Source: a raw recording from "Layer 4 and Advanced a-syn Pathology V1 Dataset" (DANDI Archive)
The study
Alpha-synuclein preformed fibrils, which seed Lewy-like aggregates, were injected into mouse primary visual cortex (V1). Neuronal calcium was then imaged in vivo, in layer 4 at 3-6 months and in another mouse line at a later stage.

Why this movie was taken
It is one of many runs following activity over months; nobody chose it for what it shows, and it may be uneventful. It is a spontaneous activity run (spont01) from live Scnn1a-Cre:GCaMP8s mouse 1271, 5 months after injection. The file does not say whether this mouse got fibrils or was a control. Two-photon imaging shows GCaMP8s, targeted mainly to layer 4 excitatory neurons; it brightens when they fire and does not label aggregates. Left: fluorescence, fixed contrast. Right: same field, dF/F against each pixel's 30th percentile in this clip, 0% (black) to +74% (white); fine speckle is noise, embossed edges are tissue motion. The 150 frames cover 0-59.6 s, about 0.4 s apart, each averaging 4 raw frames (10 Hz), so faster events are blurred. The clip is raw frames 1405-2004 of 3000, rigidly aligned (largest shift 3 px) and smoothed; bleaching is uncorrected. Scale not recorded; the view may be rotated or mirrored.

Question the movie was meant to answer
Which cells in this field change in brightness during spontaneous activity, when, and are any changes shared between cells?

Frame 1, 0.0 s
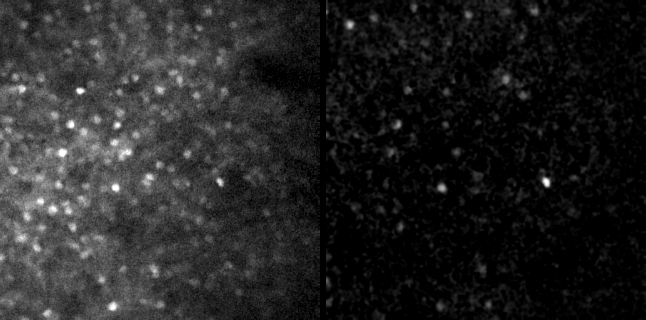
These are mostly layer 4 excitatory neurons of mouse primary visual cortex, the main recipients of visual thalamic input, which also excite one another and relay activity to other layers under the control of unlabelled inhibitory cells. When a neuron fires, calcium enters through voltage-gated channels and binds GCaMP8s, which brightens quickly and then fades over some hundreds of milliseconds as calcium is pumped out, so each 0.4 s frame shows bursts better than single spikes. The run asks which neurons fire without a set stimulus and whether they do so together; in this study that matters because alpha-synuclein aggregates might disturb synapses and excitability, though this animal's treatment is unknown.

At the start the population is sparsely active. Dozens of somata stand out from a haze of labelled neuropil and out-of-focus cells, but only a few are clearly above their own baseline: most strongly an isolated neuron in the dimmer part of the field, then one within the denser cluster and one near a corner. Several of the brightest somata show little dF/F, so their brightness probably reflects indicator level, resting calcium or focus rather than firing now. The weakly raised cells are scattered, and one frame cannot show whether they share an input.

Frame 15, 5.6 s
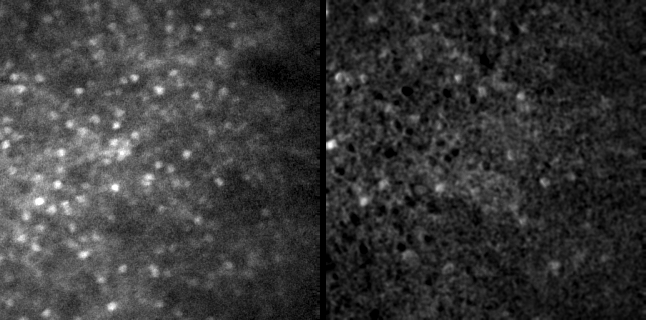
Individual layer 4 neurons take turns firing rather than bursting as one group. The cluster neuron that was already active climbs to a peak around 2.8-3.6 s and fades by 5.6 s. Because this outlasts a single GCaMP8s transient, it probably fired repeatedly. The isolated neuron that led at the start has mostly decayed by 2.0 s. Another cell overlaps the cluster neuron, rising by 2.0 s and declining after 3.6 s, while two others flare briefly, one near 2.0 s and one near 3.6 s. By 4.8 s two more are active, one at the field's edge. One overlap between distant cells does not establish shared input.

The neuropil haze also rises at 2.0, 3.6 and 5.6 s, with a drop at 2.8 s, which could reflect shared activity in dendrites and axons. At 5.6 s, however, many somata fall below baseline as the haze brightens. A small shift in focal depth, perhaps from the animal moving, explains that combination better than synchronous silencing.

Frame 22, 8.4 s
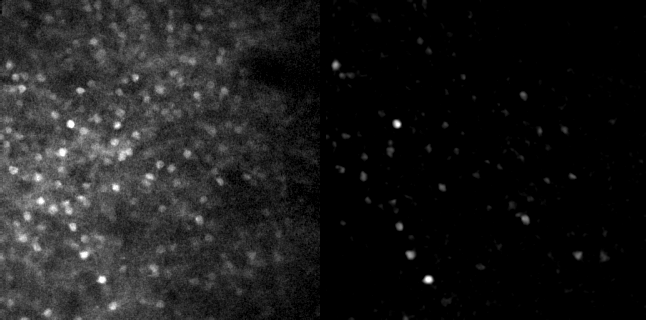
A loose group of layer 4 neurons now fires in overlapping bursts, the most shared activity so far. One neuron in the lower cluster rises sharply at 6.4 s, together with a distant cell in the sparser region, and a patch of neuropil beside the lower cluster glows at 6.4-6.8 s. A close neighbour joins at 6.8 s and a second at 7.2 s; the second becomes very bright by 7.6 s and stays so at 8.4 s. The first cell looks weaker at 7.2 s, but tissue motion blurs every soma in that frame, so this is no secure sign of two bursts. A distant pair brightens together from 7.2 s and fades by 8.4 s, while another strong neuron joins only at 8.0 s. Recurrent excitation, common thalamic input or a change in brain state could produce this overlap, but the staggered onsets argue against one synchronous volley, and chance remains possible.

At 8.4 s the haze drops about 17% and resting somata fall with it, by about 14%. Focus alone should dim some cells and brighten others, so a shared fall in neuropil activity or in the overall signal is likelier. Somata stand out because they fall less.

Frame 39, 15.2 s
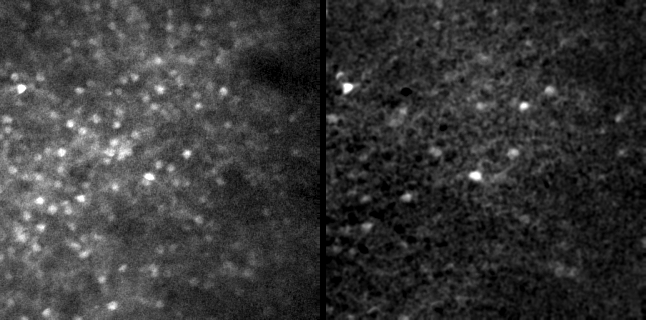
The earlier group does not sustain itself, and layer 4 passes through a lull before a different set of neurons fires. The very bright cell that shared the 8.4 s peak is nearly back to baseline by 9.6 s, while its partner in the lower cluster fades slowly until about 12.8 s, with a partial recovery near 11.2 s. A single GCaMP8s transient would be gone much sooner, so that partner probably kept firing at a falling, uneven rate.

Few neurons are strongly active at 10.8-12.0 s. One in the denser cluster then brightens at 12.8 s, a distant neuron at 13.2 s and another cluster cell at 13.6 s. That last cell has dimmed by 15.2 s, but the distant one stays bright as a central neuron and one near the edge join. This turnover fits sparse recurrent or thalamic drive reaching different cells, with only partial overlap.

The haze peaks at 15.2 s and most resting somata rise with it, so the whole field gains signal; a few stay dark, which a small focal shift could explain. The strongest cells stand far enough above the haze to be probably firing.

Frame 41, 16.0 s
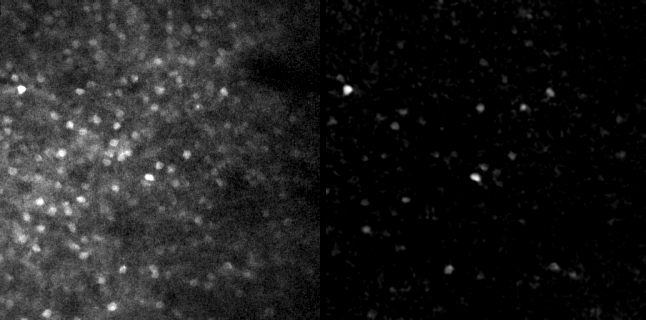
Two layer 4 neurons, one central and one near the edge of the dense cluster, keep their calcium high through 16.0 s, while other cells weaken. The pair's signals outlast 0.8 s with little loss, so each probably kept firing. Their overlap could reflect common input or chance, and one shared episode cannot decide. A third strong neuron, toward the sparser side, holds through 15.6 s and then drops by 16.0 s, as expected when firing stops and calcium is pumped out. One neuron in the lower field becomes distinct only at 16.0 s, a likely new burst, though a single frame leaves other explanations open.

The haze falls about 16% from its peak at 15.2 s and nearly all resting somata fall with it, by about 10%. A focal shift would be expected to brighten some cells as it dims others, so it is not enough; shared activity fading in axons and dendrites, or a change in total light, fits the general dimming better. The two bright neurons do not follow it.

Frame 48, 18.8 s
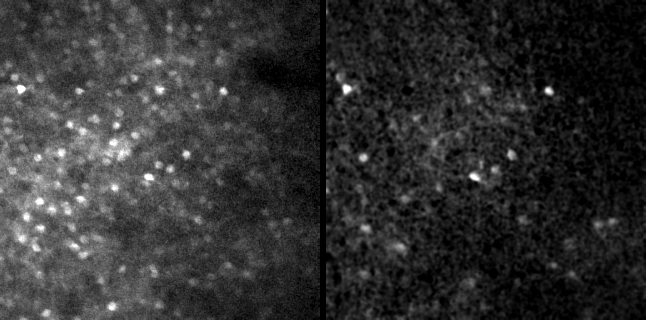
Layer 4 shifts to a new mix of active neurons, then the earlier pair brightens again together. The edge neuron begins fading by 16.4 s, while the central one stays high through 16.8 s; both are weak at 18.0-18.4 s and strong again at 18.8 s. This second overlap makes shared input or linked firing more plausible. Even so, their different declines show they are not locked together, and tissue motion at 18.4 s could exaggerate the rebound.

Other neurons fire between these peaks. One toward the sparser side rises at 17.6 s, peaks at 18.0-18.4 s and then eases. One below the centre is active at 17.6-18.0 s and fades, while a neighbour of the central cell peaks at 18.0-18.4 s. A cell in the dense cluster appears only at 18.8 s, probably a new burst. These staggered onsets argue against one synchronous volley.

The haze returns by 17.6 s, up about 17%, and nearly all resting somata rise with it. This is a gain in signal across the whole field, possibly shared neuropil activity, rather than a focal shift alone.

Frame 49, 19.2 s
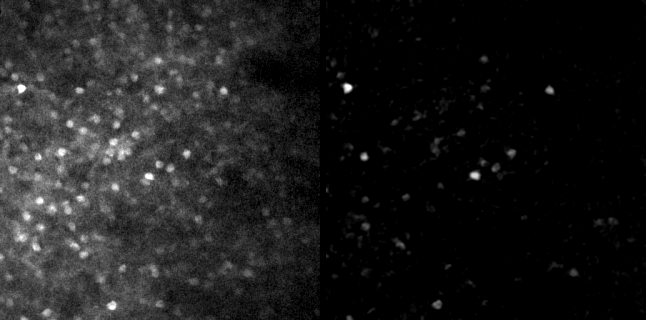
The same few layer 4 neurons keep their calcium high at 19.2 s, so firing changes little while the background around them drops. The edge and central neurons both stay bright. Because their signals survive the change in haze, their shared rebound at 18.8 s looks more like real firing than a motion effect, though whether they share an input remains open. The dense-cluster cell that appeared at 18.8 s also persists, which strengthens the case for a new burst. The neuron toward the sparser side keeps dimming, probably as its firing slows and calcium is cleared.

The neuropil falls about 15% across the field within one frame, and nearly all resting somata fall with it, by about 11%. A focal shift should brighten some cells as it dims others, so it cannot be the whole cause. Shared activity ending in axons and dendrites, partly seen as out-of-focus light over the somata, or a change in total light fits better. Several faint somata, and a clearer one in the lower field, become distinct mainly because their surroundings fall further, so they are not secure new bursts.

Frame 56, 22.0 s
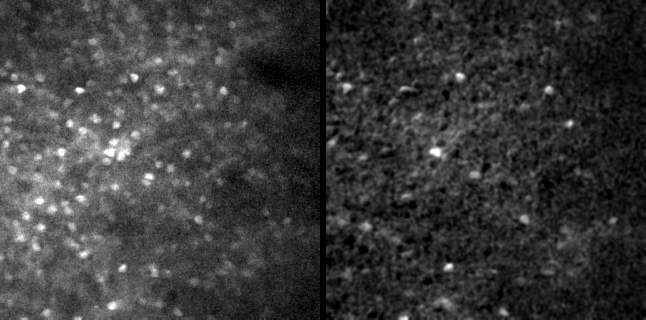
Layer 4 hands its activity to new neurons again, and the edge-central pair comes partly apart. Both fade from 19.2 to 20.8 s, but the central neuron flickers up at 20.4 s and again at 21.2-21.6 s while the edge neuron stays only moderately raised. The central cell therefore probably fired extra bursts without matching ones in its partner, weakening the case for tightly linked firing. The sparser-side neuron no longer dims steadily; its calcium stays raised through 22.0 s, probably through continued firing.

A lower-field neuron builds from 20.8 s to a peak at 22.0 s, while its neighbour peaks at 21.2 s and fades. At 22.0 s, one neuron in the dense cluster and another above it become bright within a single frame, likely sharp new bursts. Their coincidence could reflect common input or chance.

The haze climbs about 9% from 21.2 to 22.0 s. Roughly three-quarters of resting somata rise with it, while dark, embossed ones show that the tissue also moved, so shared neuropil activity and motion may both contribute.

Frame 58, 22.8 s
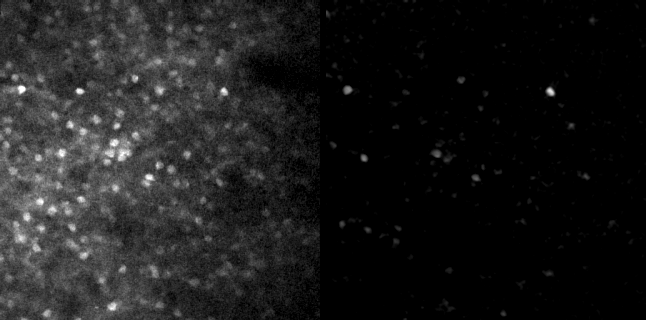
Firing winds down in the neurons that burst at 22.0 s while a few others carry on. The dense-cluster neuron, the one above it and the lower-field neuron all weaken by 22.4 s, before the largest drop in haze, and by 22.8 s the last two are faint. Their quick decline fits brief bursts followed by calcium clearance. The neuron toward the sparser side instead brightens at 22.4-22.8 s as its surroundings darken, so it probably fired again. The edge neuron of the earlier pair also rises at 22.4 s, without a matching surge in the central one, and eases by 22.8 s. Activity is therefore being redistributed rather than switched on or off as a group.

The neuropil falls about 19% by 22.8 s, most of it in the last 0.4 s, and almost every resting soma falls with it, so shared neuropil activity or total light has changed, not only focus. The dense-cluster cell first seen at 18.8 s is distinct again from 22.4 s, and may simply stand out against darker surroundings.

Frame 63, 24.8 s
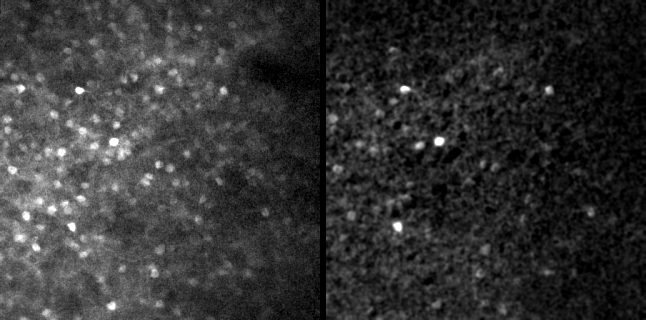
Three well-separated layer 4 neurons end this interval with a shared surge in calcium. One in the dense cluster was mildly raised from about 23.2 s and one in the lower field was faintly raised at 24.4 s; both jump at 24.8 s, together with a third above the cluster. The two early rises suggest weak firing that became bursts. Common input or a brief rise in recurrent excitation could align them, but one coincidence among many cells may be chance, and most labelled neurons do not join.

Before this, a neuron near the lower edge builds from 23.2 s, peaks around 23.6-24.0 s and fades, while another in the lower cluster peaks at 23.6 s. The sparser-side neuron declines slowly through 24.8 s, as its firing tapers and calcium is cleared.

The haze recovers gradually from 23.6 s, then jumps at 24.8 s as dark somata return. Changing focus may therefore sharpen the apparent synchrony, though the three cells brighten far more than their surroundings.

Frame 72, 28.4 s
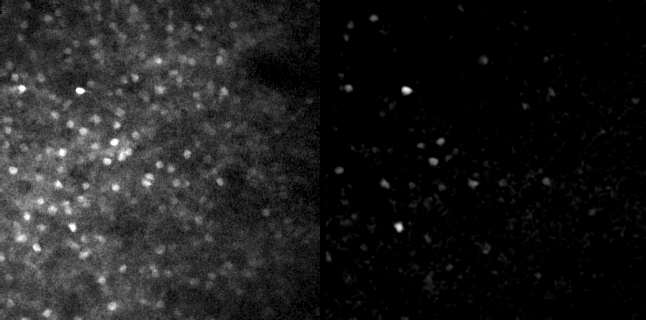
The shared surge widens before it breaks up, giving some of the densest activity so far. At 25.2 s a neuron at the outer edge of the cluster, one far out in the sparser region and several in the lower field join the first three within 0.4 s, so about ten neurons are strongly raised together. The late lower-field cells are brief and gone by 26.0 s. An onset this tight across distant cells makes common input or a short rise in recurrent excitation plausible, though tissue movement in these frames may sharpen it.

The group then separates. The neuron above the dense cluster stays bright through 28.4 s, far longer than one GCaMP8s transient, so it probably keeps firing. The cluster neuron is strong through 26.0 s but weak by 27.2 s, and the outer-edge one fades by 28.0 s, fitting an end to firing and calcium clearance. The first lower-field neuron dips at 26.4 s and is bright again at 26.8-28.0 s, probably a second burst. The row of bright spots at 26.4 s is tissue movement.

The haze falls between 27.2 and 28.0 s, with nearly all resting somata, while the two persistent neurons stay bright. Faint somata emerging by 28.4 s are not secure bursts.

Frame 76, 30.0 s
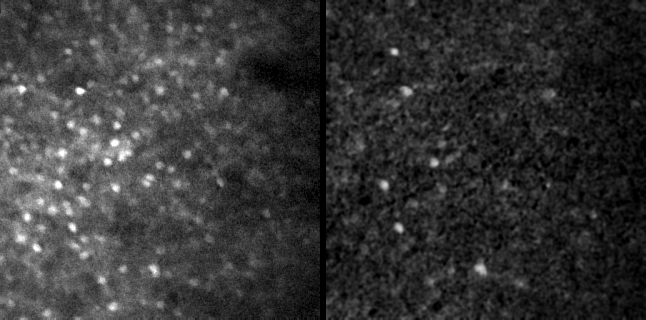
Layer 4 activity passes on again, with sustained firing in some neurons overlapping new bursts in others. The lower-field neuron holds its calcium high through 30.0 s, so its second burst has probably become prolonged firing. The neuron above the dense cluster fades from 28.8 s even as the haze rises, fitting slowing firing and calcium clearance. Between them, another neuron builds from 28.4 s, peaks at 29.6 s and eases; this gradual rise suggests several spikes adding up rather than one sharp burst.

At 30.0 s a neuron near the lower edge brightens abruptly, while one near the upper edge, faint at 29.6 s, becomes distinct. Both stand well above their surroundings, so new bursts are likely, but their different onsets give little support for a common trigger.

The haze rises steadily from 29.2 s as most of the faint somata seen at 28.4 s disappear, supporting the view that they were not secure bursts. One dense-cluster cell instead remains and brightens at 30.0 s, so it may be firing.

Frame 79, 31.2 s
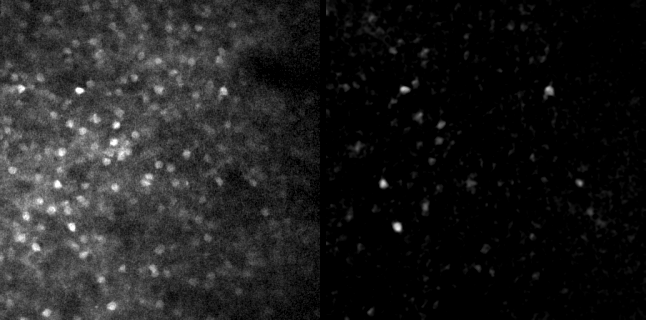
Layer 4 splits into neurons that keep firing and neurons whose bursts are brief. Three on the denser side, one in the lower field, one in the dense cluster and one above it, reach their highest calcium by about 30.8 s and remain raised at 31.2 s, so each probably fired repeatedly. They overlap, but they were already active at different levels by 30.0 s, so nothing here shows a common trigger.

The lower-edge neuron that surged at 30.0 s weakens within 0.4 s, while the upper-edge one holds until 30.4 s and is faint by 30.8 s. Both courses fit short bursts followed by calcium clearance. Another cell at the outer edge of the dense side flares only at 30.4 s.

Toward the sparser side, one neuron appears at 30.8 s and persists, and another, weakly raised earlier, brightens sharply at 31.2 s. The second rises against a collapsing haze, so renewed firing is likely, although refocusing may sharpen it. The faint cluster somata seen at 31.2 s are less secure.

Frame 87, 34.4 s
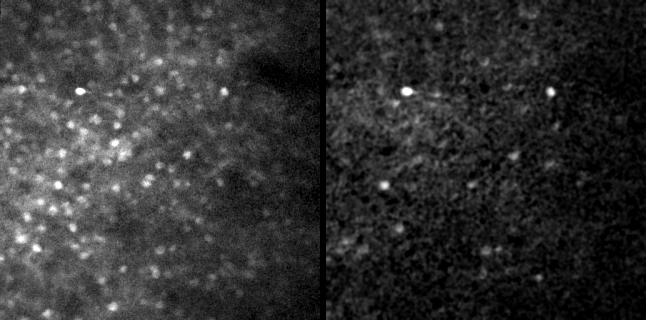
Layer 4 keeps a few neurons firing while the three that overlapped earlier separate. The dense-cluster neuron stays high throughout, strongest around 32.8 s, so repeated firing probably sustains its calcium. The lower-field neuron is much weaker by 32.4 s and stays low, as expected when firing slows and calcium is cleared. The neuron above the cluster dips at 32.4-32.8 s, recovers by 33.2 s and is brightest at 34.4 s, probably a fresh burst. Toward the sparser side, the neuron that surged at 31.2 s peaks near 32.4 s and remains strong, supporting real firing over refocusing.

Briefer activity comes and goes around them. A central neuron and a close pair below it are raised from 32.0 s to 32.8 s, then fade unevenly. Another cell nearby flares at 34.0 s and has eased by 34.4 s. The overlap could reflect shared input or chance.

The haze is lowest at 31.6 s and high by 34.0-34.4 s, when nearly all resting somata rise with it. The faint cluster somata disappear as their surroundings brighten, so they were probably not bursts.

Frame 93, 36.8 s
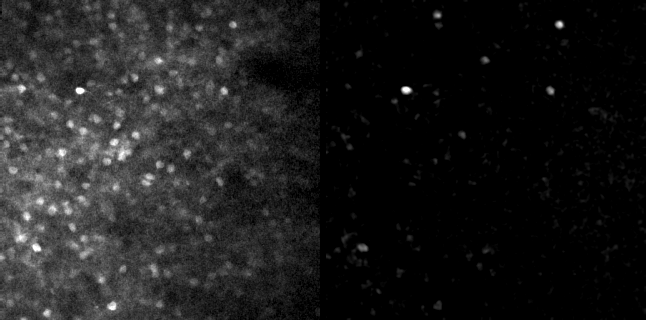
Two layer 4 neurons keep firing while a third stops and a new one joins. The neuron above the dense cluster stays intensely bright throughout and barely changes as the haze rises and falls, so repeated firing probably sustains its calcium. The dense-cluster neuron instead ends its long active period: it weakens at 34.8 s and is nearly gone by 35.2 s, even as the haze recovers, as expected when firing stops and calcium is cleared. The sparser-side neuron drops early, then holds at a lower level, suggesting slower continued firing.

A neuron near the upper edge appears at 36.0 s and becomes very bright by 36.4 s, before the haze collapses, so a new burst is likely. Two central neighbours also brighten at 36.0 s; one fades by 36.8 s and the other lingers weakly. Shared input could explain the matching onset, but so could chance, and the two long-active cells show no matching surge.

At 36.8 s the haze falls below baseline almost everywhere, so the faint somata that emerge then are not secure bursts.

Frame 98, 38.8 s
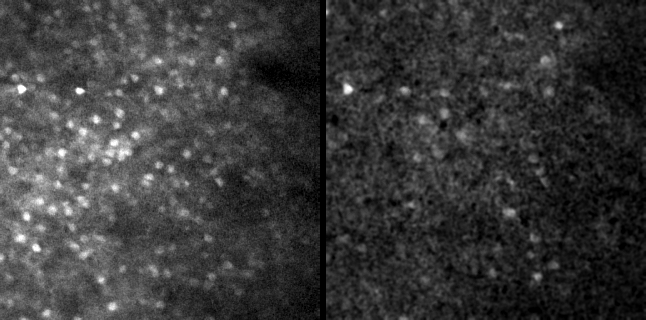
Layer 4 passes its strongest activity from one neuron to another: the cell above the dense cluster stops its long run as the edge neuron, active with the central cell at 15.2-19.2 s, fires again. The first stays intense through 37.2 s, then fades to a weak signal by 38.8 s. Because it dims while the haze brightens, slowing firing and calcium clearance explain it better than focus. The edge neuron is only faintly raised at 37.6-38.0 s, surges at 38.4 s and stays bright at 38.8 s, a likely sharp burst followed by more firing. The central cell does not join it, which weakens the case for a fixed link between them. Nothing here shows that one event caused the other.

The bright upper-edge neuron drops by 37.2 s, partly because motion blurs that frame, but keeps a moderate signal to the end, while the sparser-side neuron becomes faint. Two neighbours low in the sparser region appear together at 38.4 s, and another above them at 38.8 s. These weak rises may be bursts, possibly with shared input, but they coincide with the jump in haze, so they are not secure.

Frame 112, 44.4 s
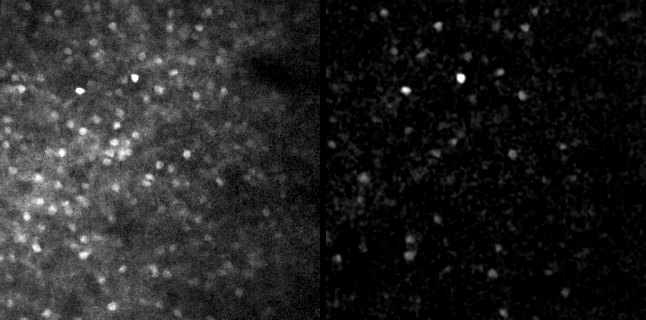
Layer 4 activity moves back to the neuron above the dense cluster, whose fading at 38.8 s now looks like a pause rather than the end of its firing. It is still weak at 39.6 s, strong by 40.8 s and stays bright through 44.4 s, probably from a new run of spikes. Before it returns, several scattered cells flare briefly at 39.2 s, and an upper-edge neuron is strong from 40.4 to 41.6 s. The outer-edge neuron dims by 40.8 s and is lost by 42.4 s, as expected when firing stops and calcium is cleared.

Two neurons on the sparser side of the returning cell then join in turn. The farther is bright at 41.6-42.4 s and fades; the nearer, which burst briefly at 22.0 s, is faint at 41.6 s, surges by 42.4 s and stays intense through 44.4 s. Recurrent excitation or common input could link these overlapping bursts, but staggered onsets and different durations leave chance open. A central neuron is raised from 42.8 s and eases by 44.4 s, and one low in the sparser region flashes at 43.2 s.

The haze falls at 43.2 s, partly recovers at 44.0 s and drops again while the two strongest cells stay bright, so they are probably still firing.

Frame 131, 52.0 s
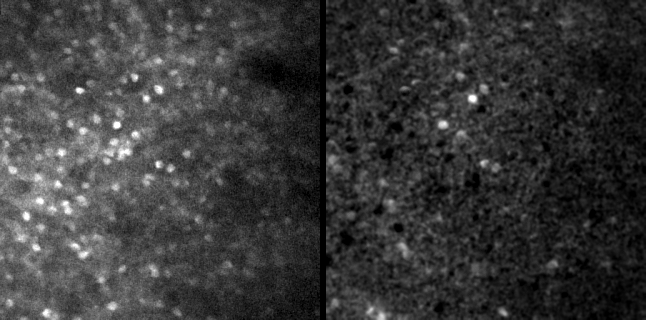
Layer 4 activity passes from the long-firing neuron above the dense cluster to two cells between that cluster and the sparser region. The neuron above the cluster stays intense through 48.0 s, across two falls in haze, so repeated firing probably sustains its calcium. It is weak by 49.6 s and lost by 52.0 s even as the haze rises, fitting an end to firing and calcium clearance. Its nearer partner drops to a modest signal at 45.6 s but rebounds strongly at 46.0-46.8 s and again at 47.6 s, probably with new bursts, before fading from 48.0 s.

Several dense-cluster neurons brighten together at 46.8 s. Two stay clear at 48.0 s as their surroundings darken, supporting firing over focus; the others weaken. A cell at the field's edge flares at 47.6 s. By 49.6 s few cells are strong. The two takeover cells appear together at 50.0 s; one surges at 50.4 s while its neighbour rises more slowly and is brightest at 51.6-52.0 s. A lower-edge neuron is also strong at 50.8-51.2 s. Shared input could explain the overlap, but the unequal courses leave chance open. At 52.0 s a central pair is also raised, less securely, because dark somata and edge distortions mark tissue movement.

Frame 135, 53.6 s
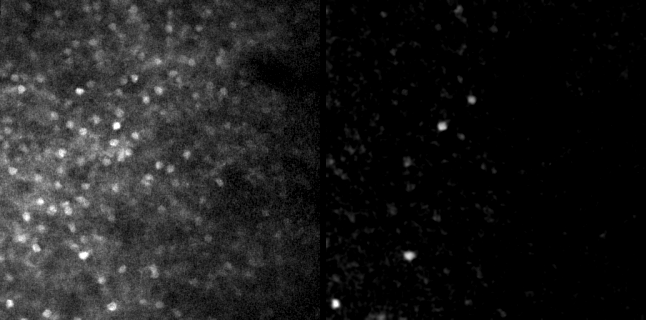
Two more layer 4 neurons begin firing while the pair that took over at 52.0 s starts to separate. One lies in the lower field, the same cell that opened the grouped bursts at 6.4 s, and the other near the field's corner. Both are modestly raised at 52.8 s, surge at 53.2 s and stay strong at 53.6 s as the haze collapses below baseline, so they probably fired sharp bursts rather than being refocused. Their matching rise could reflect common input or recurrent drive, but one shared onset may be chance, and the earlier pair shows no surge with them.

Within that pair, the cell nearer the dense cluster stays bright, probably through continued firing, while its neighbour dims, as when firing slows and calcium is cleared. Their stretched outlines at 52.4 s are tissue motion. The central pair remains raised at 52.8 s, when the distortion has eased, then fades, making a brief real burst more plausible than it seemed. A dense-cluster neuron appears at 52.8 s and weakens by 53.6 s.

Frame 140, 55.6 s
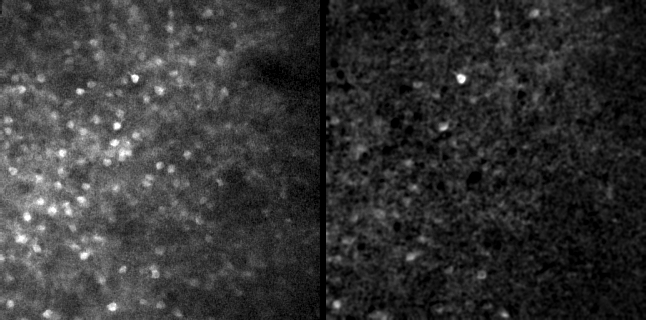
Layer 4 returns its strongest signal to a neuron just beyond the pair, as the cells that were firing at 53.6 s wind down at different rates. This is the neuron that fired alongside the long-running cell at 42.4-47.6 s. It is not distinct at 54.8 s, surges at 55.2 s and is brighter still at 55.6 s. It rises far more than the haze, so a sharp burst with continuing spikes is likely. Neither its former partner nor any other cell matches its surge, so this onset offers no evidence of shared drive.

In the pair, the neighbour is faint by 54.4 s while the cell nearer the dense cluster dims slowly and remains raised, probably firing at a lower rate. The lower-field and corner neurons, which surged together, also separate: the first weakens by 54.4 s, whereas the second stays strong until about 55.2 s. Their shared onset therefore did not lead to matched firing.

The haze is lowest at 54.0-54.4 s, then climbs more than a quarter by 55.6 s. Nearly every resting soma climbs with it, so a focal shift alone is unlikely; shared neuropil activity or a change in total light fits better. Weak rises near the upper edge and in the lower field, seen then, are not secure bursts.

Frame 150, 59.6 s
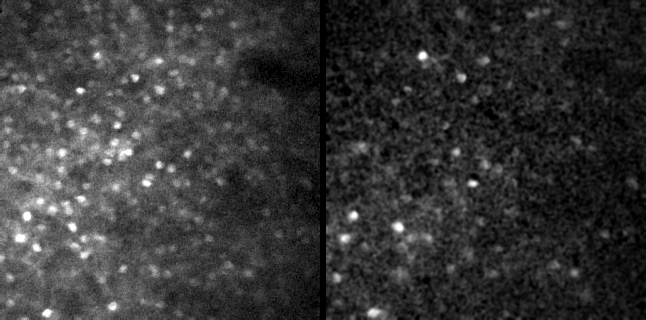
Layer 4 ends the clip with several overlapping bursts, but again no population-wide event. The neuron that surged at 55.2 s stays intense through 56.8 s, then drops to a lower, fluctuating signal that lasts to the end, probably through slower firing. Two adjacent upper-edge neurons peak together at 56.8 s and fade by 57.6 s. Five others are then bright: a lower pair, a central cell, one in the dense cluster and the neighbour from the pair of 52.0 s, which fires again. The lower pair is faint by 58.8 s and the central cell weakens by 59.6 s, while the dense-cluster cell persists.

Two more neurons rise at 58.4 s and strengthen at 58.8 s as the haze dips: the lower-field neuron that fired for long at 24.8-32 s, and one near the central cell. They stay strong when the haze recovers, favouring firing over focus. Another above the cluster is weaker at 58.8 s and bright by 59.6 s.

Close neighbours sharing an onset could receive common input, but no group stays matched. Across the minute, activity has been sparse and rotating, with the same few neurons returning and only partial overlaps.

